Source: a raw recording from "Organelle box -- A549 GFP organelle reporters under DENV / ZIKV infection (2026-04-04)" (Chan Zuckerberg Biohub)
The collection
Live A549 human lung adenocarcinoma cells, each well carrying one GFP-tagged organelle marker, were filmed in 3D on a spinning-disk confocal uninfected, with Dengue virus or with Zika virus, generally one well per condition. It is a survey of organelles over the course of infection; nobody chose this field for what it shows, and it may be uneventful.
This movie: one field of well C2, Dengue virus condition. Left, GFP-tagged NCLN, a marker for endoplasmic reticulum, as the archive's maximum projection, which may not span the whole cell depth; gamma 0.7, fixed contrast, brightest parts can saturate. Right, label-free phase reconstructed from brightfield, one plane, so the panels need not show the same depth. 0.352 µm per pixel. Five frames, at 0, 6, 12, 18 and 24 h after the first; filming began a few hours after virus was added, dose not given. No channel reports which cells are infected. Cells can move, divide or detach unseen between frames. Bleaching, drift and focus are uncorrected. Fields of one well may overlap and are not independent replicates. Companion movies show Zika (well C3) and uninfected cells (well C1).

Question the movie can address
Do the distribution and brightness of the ER marker, and the shape and number of cells, change or stay the same over 24 h in the Dengue well?

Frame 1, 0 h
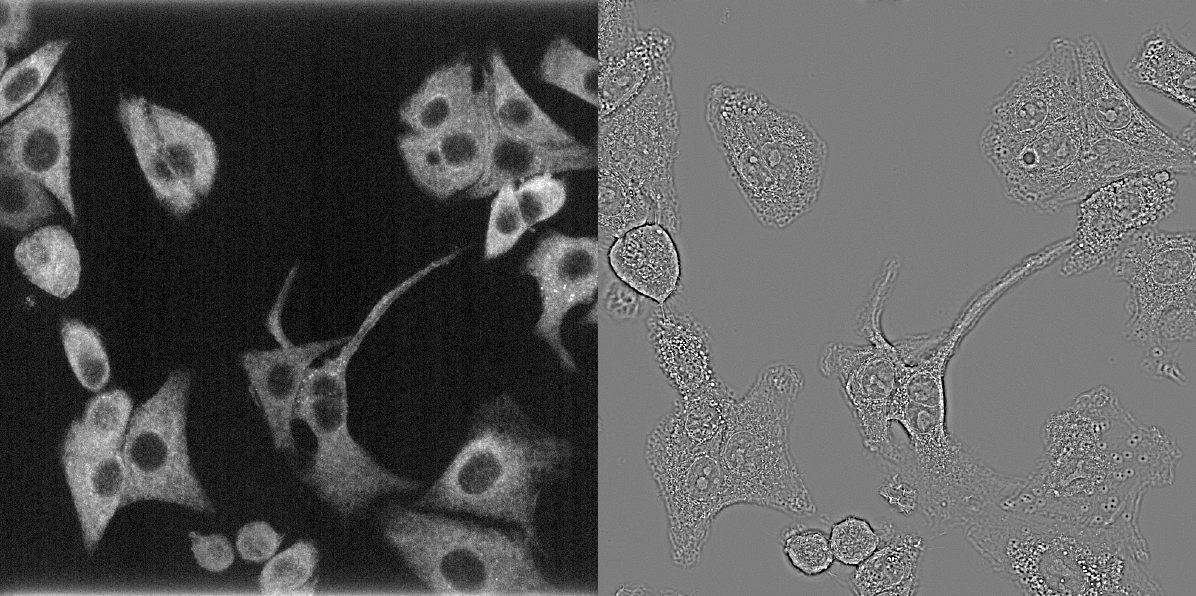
These A549 lung epithelial cells carry GFP on NCLN (nicalin), an ER membrane protein that, in other work, associates with the Sec61 translocon and helps insert proteins with several membrane spans (PMC7505659). The ER is also where Dengue virus makes its polyprotein, folds membrane into replication compartments and assembles particles, so the experiment probes whether infection reorganises this organelle or harms the cell. Virus was added a few hours ago, so this is an early time point and not an uninfected baseline, and nothing shows which cells are infected.

For now the ER looks ordinary: NCLN spreads through the cytoplasm as a fine, nearly continuous haze, leaves the nuclei dark and thins toward the flat cell margins. No cell shows a dominant perinuclear mass. In the central group, a cell with two closely apposed nuclei has small bright puncta beside them, of unknown meaning. Compact cells look brighter, probably because more ER is stacked in a thicker body, though expression may differ too.

The cells are sparse and mostly attached and spread, and the paired-nuclei cell extends its ER into a long, tapering process. A few cells are rounded. One in the left-hand column shows thread-like texture in phase and no clear dark nucleus, so it is probably entering mitosis. Two small neighbours near the lower edge could be recent daughters or poorly attached cells; one frame cannot decide.

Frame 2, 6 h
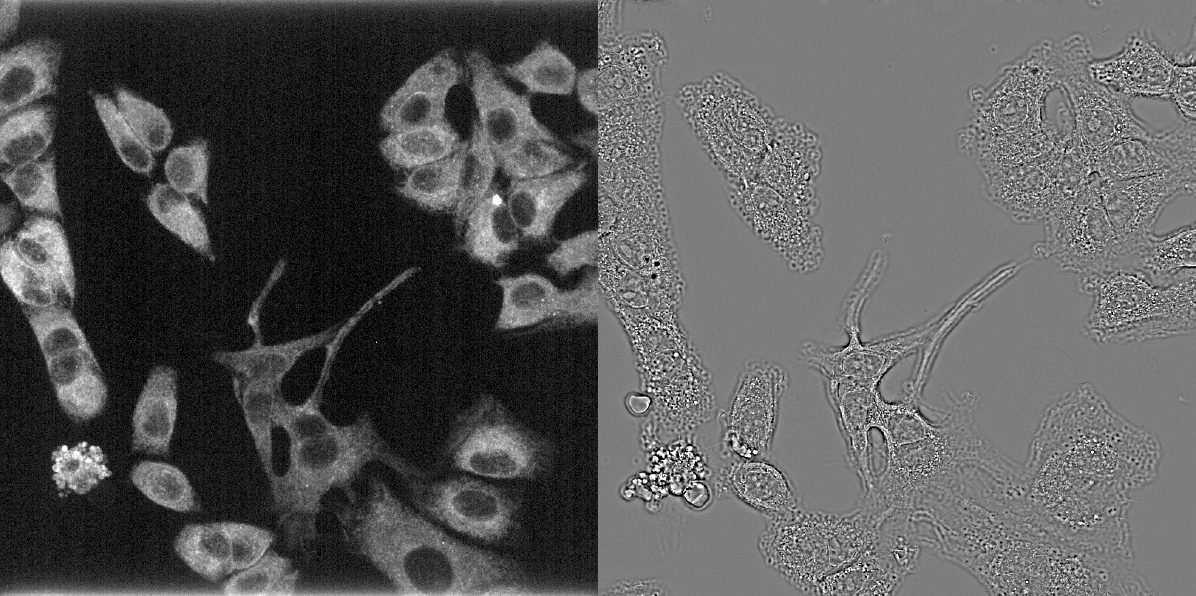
The population is mostly still growing and moving, while one cell has died. Beside the left-hand column of cells, a body has broken into a cluster of NCLN-bright blebs, and phase shows the same granular fragments. This looks like apoptosis, with ER membrane packed into the blebs. Its parent cannot be traced across the 6 h gap, and a single death cannot be pinned on Dengue, since uninfected cultures lose cells too.

Division outpaces that loss. The isolated island at upper left held two adjoining nuclei and now holds four nucleated bodies, so both cells probably divided unseen. In the left column, two nuclei lie where the rounded, probably mitotic cell stood, and one large cell at lower right is probably now two with smaller nuclei. The small rounded pair near the lower edge is gone and two attached cells lie close together at nearly the same place; they probably spread there, but identity is uncertain.

In surviving cells NCLN remains a cytoplasmic network. Rims around several nuclei look clearer, as expected from ER continuous with the nuclear envelope, though focus could sharpen them. One cell at upper right has a bright spot of unknown nature. No general ER collapse is visible. The central group keeps its long processes, with gaps opening between its cells.

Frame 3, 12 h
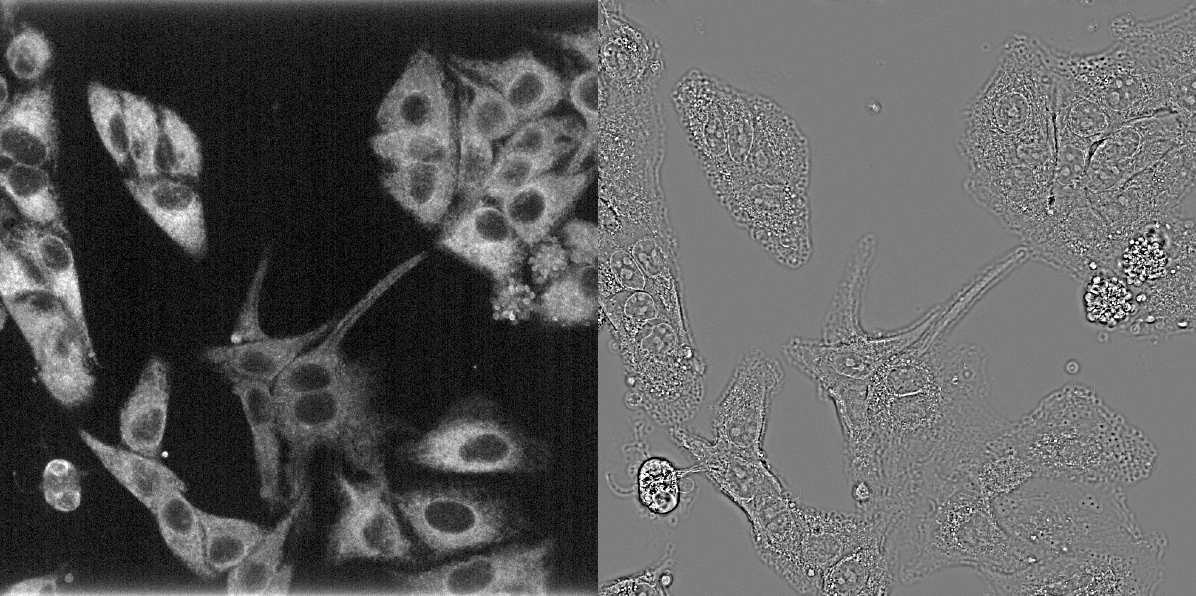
Most cells keep an attached, spread form, but death continues and some living cells begin to gather their ER. At the lower edge of the upper-right cluster, two bodies have broken into NCLN-positive blebs, with matching dense granules in phase, again resembling apoptosis. Near the earlier fragmented cell sits a smaller, compact body with ring-like NCLN membranes at both ends. Its granular phase texture favours a shrunken dying cell; late division is less likely, and its identity with the earlier body is unproven. Dengue could contribute, but so could ordinary turnover.

In the upper-left island and parts of the left column, NCLN is brighter and packed to one side of the nucleus, leaving the rest of the cytoplasm darker. Dengue and Zika are known to draw ER into dense perinuclear replication compartments (PMC10754076), so infection is a candidate; a thick, crowded cell that displaces its ER is another. The central group stays dim and evenly filled, so the change is not general. The earlier bright spot at upper right is no longer evident.

Living cells are also spreading and remodelling their contacts: the area covered by cells rises from about 36% to 42% of the field, the central group closes its gaps while keeping its long processes, and separate cells near the lower edge form an elongated chain.

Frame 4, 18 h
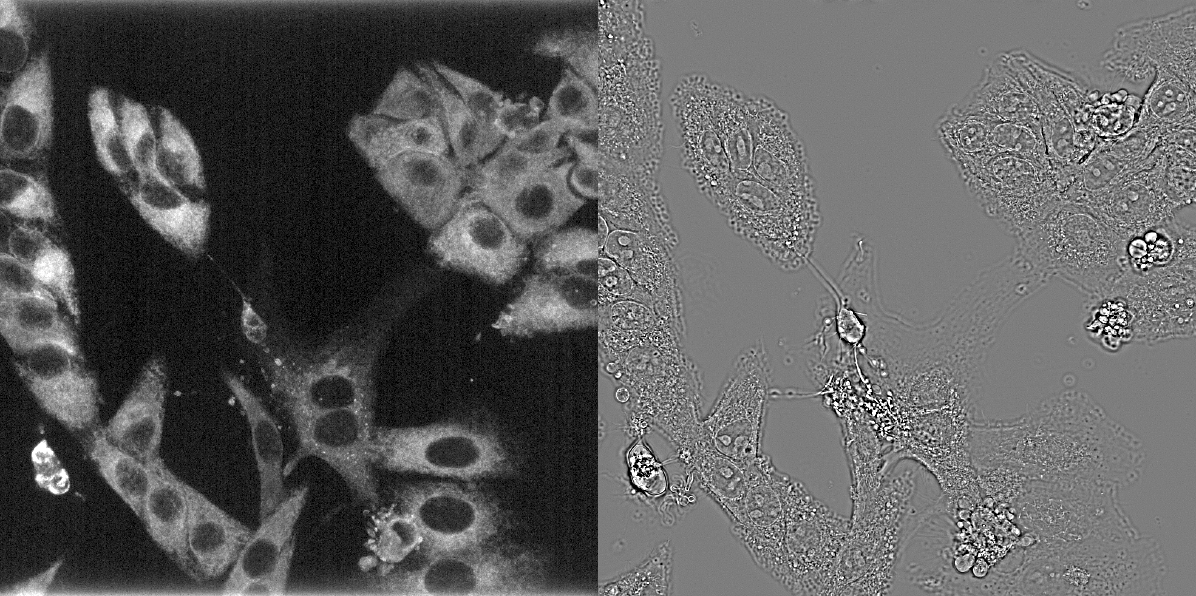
Cell death has accelerated: at least three new dying or fragmented sites appear, more than in either earlier interval. In the central group, the upper process-bearing cell is gone. Granular debris, scattered NCLN-positive fragments and a small shrunken body on a thin tether toward the upper-left island lie where it was, so it probably collapsed and left this material behind. A spiky cell near the lower edge is replaced by a blebbed body, and another lies within the upper-right cluster. Apoptosis fits; Dengue-driven death is plausible, but infection status and cause remain unknown.

The compact body at lower left is brighter and more crumpled, which favours dying over division. The older fragments beside the upper-right cluster persist in phase but their NCLN is harder to see; they may sit partly outside the projected depth or against bright neighbours, so loss of the marker is not shown.

A living left-column cell now holds a dense NCLN mass, about 10 µm across and near saturation, beside an intact nucleus with clear nucleoli. ER seems to have gathered there without the cell breaking up, and the upper-left island stays similarly uneven. This could be infection-driven ER clustering or ER packed into a thick cell body.

The neighbouring central cell, whose two nuclei have stayed paired since the start, shows small NCLN puncta, as at 0 h; nearby debris may add to them. Most other survivors keep an even ER network.

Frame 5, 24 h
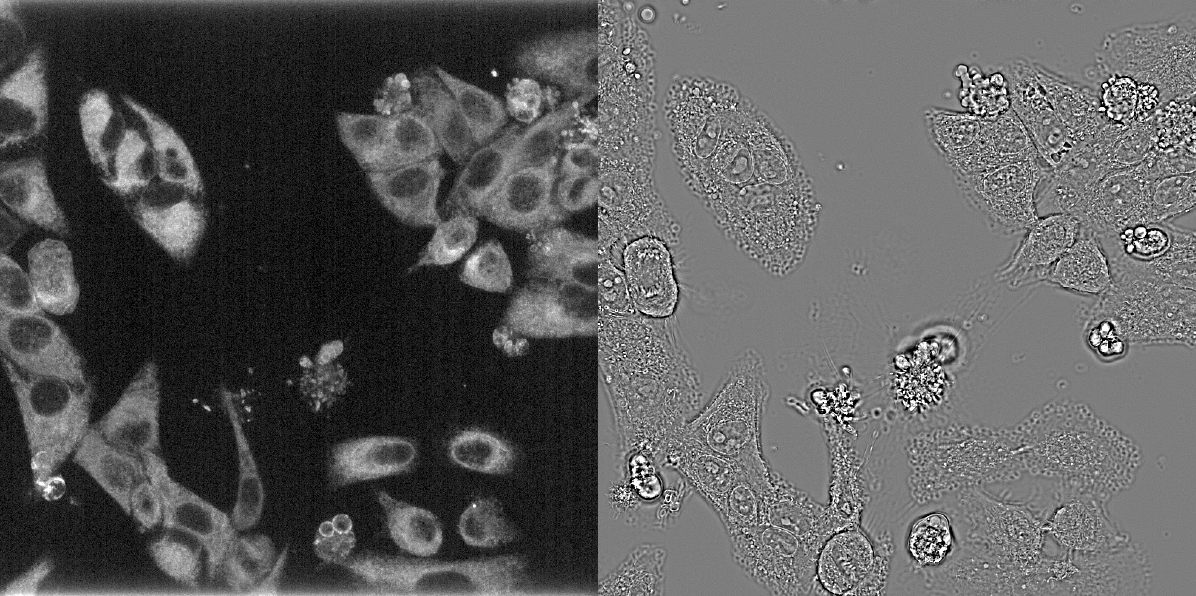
Death and division now run side by side. The central paired-nuclei cell is gone, and a granular clump studded with NCLN-positive fragments lies near its place, so it probably died. Because it had puncta at 0 h and survived for at least 18 h, its puncta were not a dependable sign of imminent death. The upper-right cluster gains at least two blebbed bodies. Near the lower edge, the earlier dying body is probably the one now rounded, with NCLN ringing two vesicle-like blebs. The older fragments beside the upper-right cluster again show NCLN in their vesicles, so dead cells can probably hold ER membrane protein for about 12 h.

Yet at lower right, two large-nucleus cells have given way to two pairs with smaller nuclei, each pair still joined by a thin bridge in phase, as after recent cytokinesis. The bright cell below the upper-right cluster is replaced by two smaller neighbours, probably its daughters. In the left column, near where the dense NCLN mass lay at 18 h, a rounded cell has two separated chromatin bands in phase, so it is in anaphase or telophase. Another rounded cell at the lower edge may also be in mitosis.

In the upper-left island NCLN remains packed into dense patches beside the nuclei, while most other survivors keep it throughout the cytoplasm. Over 24 h, deaths accumulate without population-wide ER collapse; this field alone cannot show whether Dengue caused them.

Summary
NCLN marks the ER, a membrane network continuous with the nuclear envelope; in other work, Dengue replicates on this network. At 0 h, a few hours after virus was added, the A549 cells were sparse and mostly spread, with NCLN throughout the cytoplasm and dark nuclei. By 6 h the upper-left island had gone from two to four nucleated cell bodies, probably through division, while one cell had broken into NCLN-positive blebs. Two more fragmented bodies appeared by 12 h, when NCLN in the island and parts of the left column became packed to one side of the nucleus. At 18 h at least three new death sites were present, one where the upper process-bearing cell of the central group had been, and a living left-column cell held a dense NCLN mass about 10 µm across. By 24 h the central paired-nuclei cell had probably died too. Meanwhile, bridged pairs of smaller cells replaced larger ones at lower right, and one left-column cell was caught separating its chromosomes. Most survivors kept a cytoplasmic ER network, as growth and apoptosis-like death proceeded together.

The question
Yes for this field; the cause stays open. Most living cells keep NCLN in the cytoplasm and around nuclei, without population-wide collapse, but a minority concentrate it beside the nucleus from 12 h. Average NCLN brightness in cells falls only about 7%; the island brightens by 12 h and then fades back, while the central group stays dim. Saturation, thickness and bleaching limit comparison. Cell shape and number clearly turn over: blebbed bodies go from none at 0 h to about nine at 24 h, despite divisions. Cells cover 34% of the field at 0 h, 43% at 18 h and 40% at 24 h. Two other Dengue fields of this well also accumulate bodies and stop expanding. In three uninfected fields bodies stay rare without accumulating, and cover grows 1.5 to 1.8-fold, against 1.2 to 1.3-fold with Dengue. This fits an effect of Dengue, but each condition is one well, so a well difference cannot be excluded, and no channel links any single death to infection.

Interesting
1. The central cell with paired nuclei kept both from 0 to 18 h, then was probably lost as the field's deaths accumulated. It may have been binucleate after failed cytokinesis, or two tightly joined cells. Its NCLN puncta were visible at 0 h as well as 18 h, so they need not mean ER breaking up before death. Confidence is low to moderate. Imaging every 10 minutes with membrane, caspase and viral-antigen reporters would test this.

2. NCLN gathers into dense patches beside nuclei in the upper-left island from 12 h and in a left-column cell at 18 h. Similar patches appear in the other two Dengue fields and are less evident in the uninfected ones. In other work, Dengue and Zika draw ER into perinuclear replication compartments, rising from about 16 h in Zika-infected cells (PMC10754076), so this is a good candidate. Crowding in a thick island could also displace ER, and an anaphase or telophase cell later lay near the left-column mass. The pattern is clear, its cause uncertain. Full-depth stacks, a second ER marker and double-stranded RNA staining would help.

3. Dying bodies differ: some keep bright NCLN or rings around vesicle-like blebs, and the fragments beside the upper-right cluster were hard to see at 18 h but showed NCLN vesicles again at 24 h. ER membrane protein thus seems to persist in sealed blebs for many hours, with apparent dimming probably due to depth. Confidence is moderate. Annexin V and a membrane-impermeant DNA dye, filmed frequently through the full depth, could separate the stages of death.

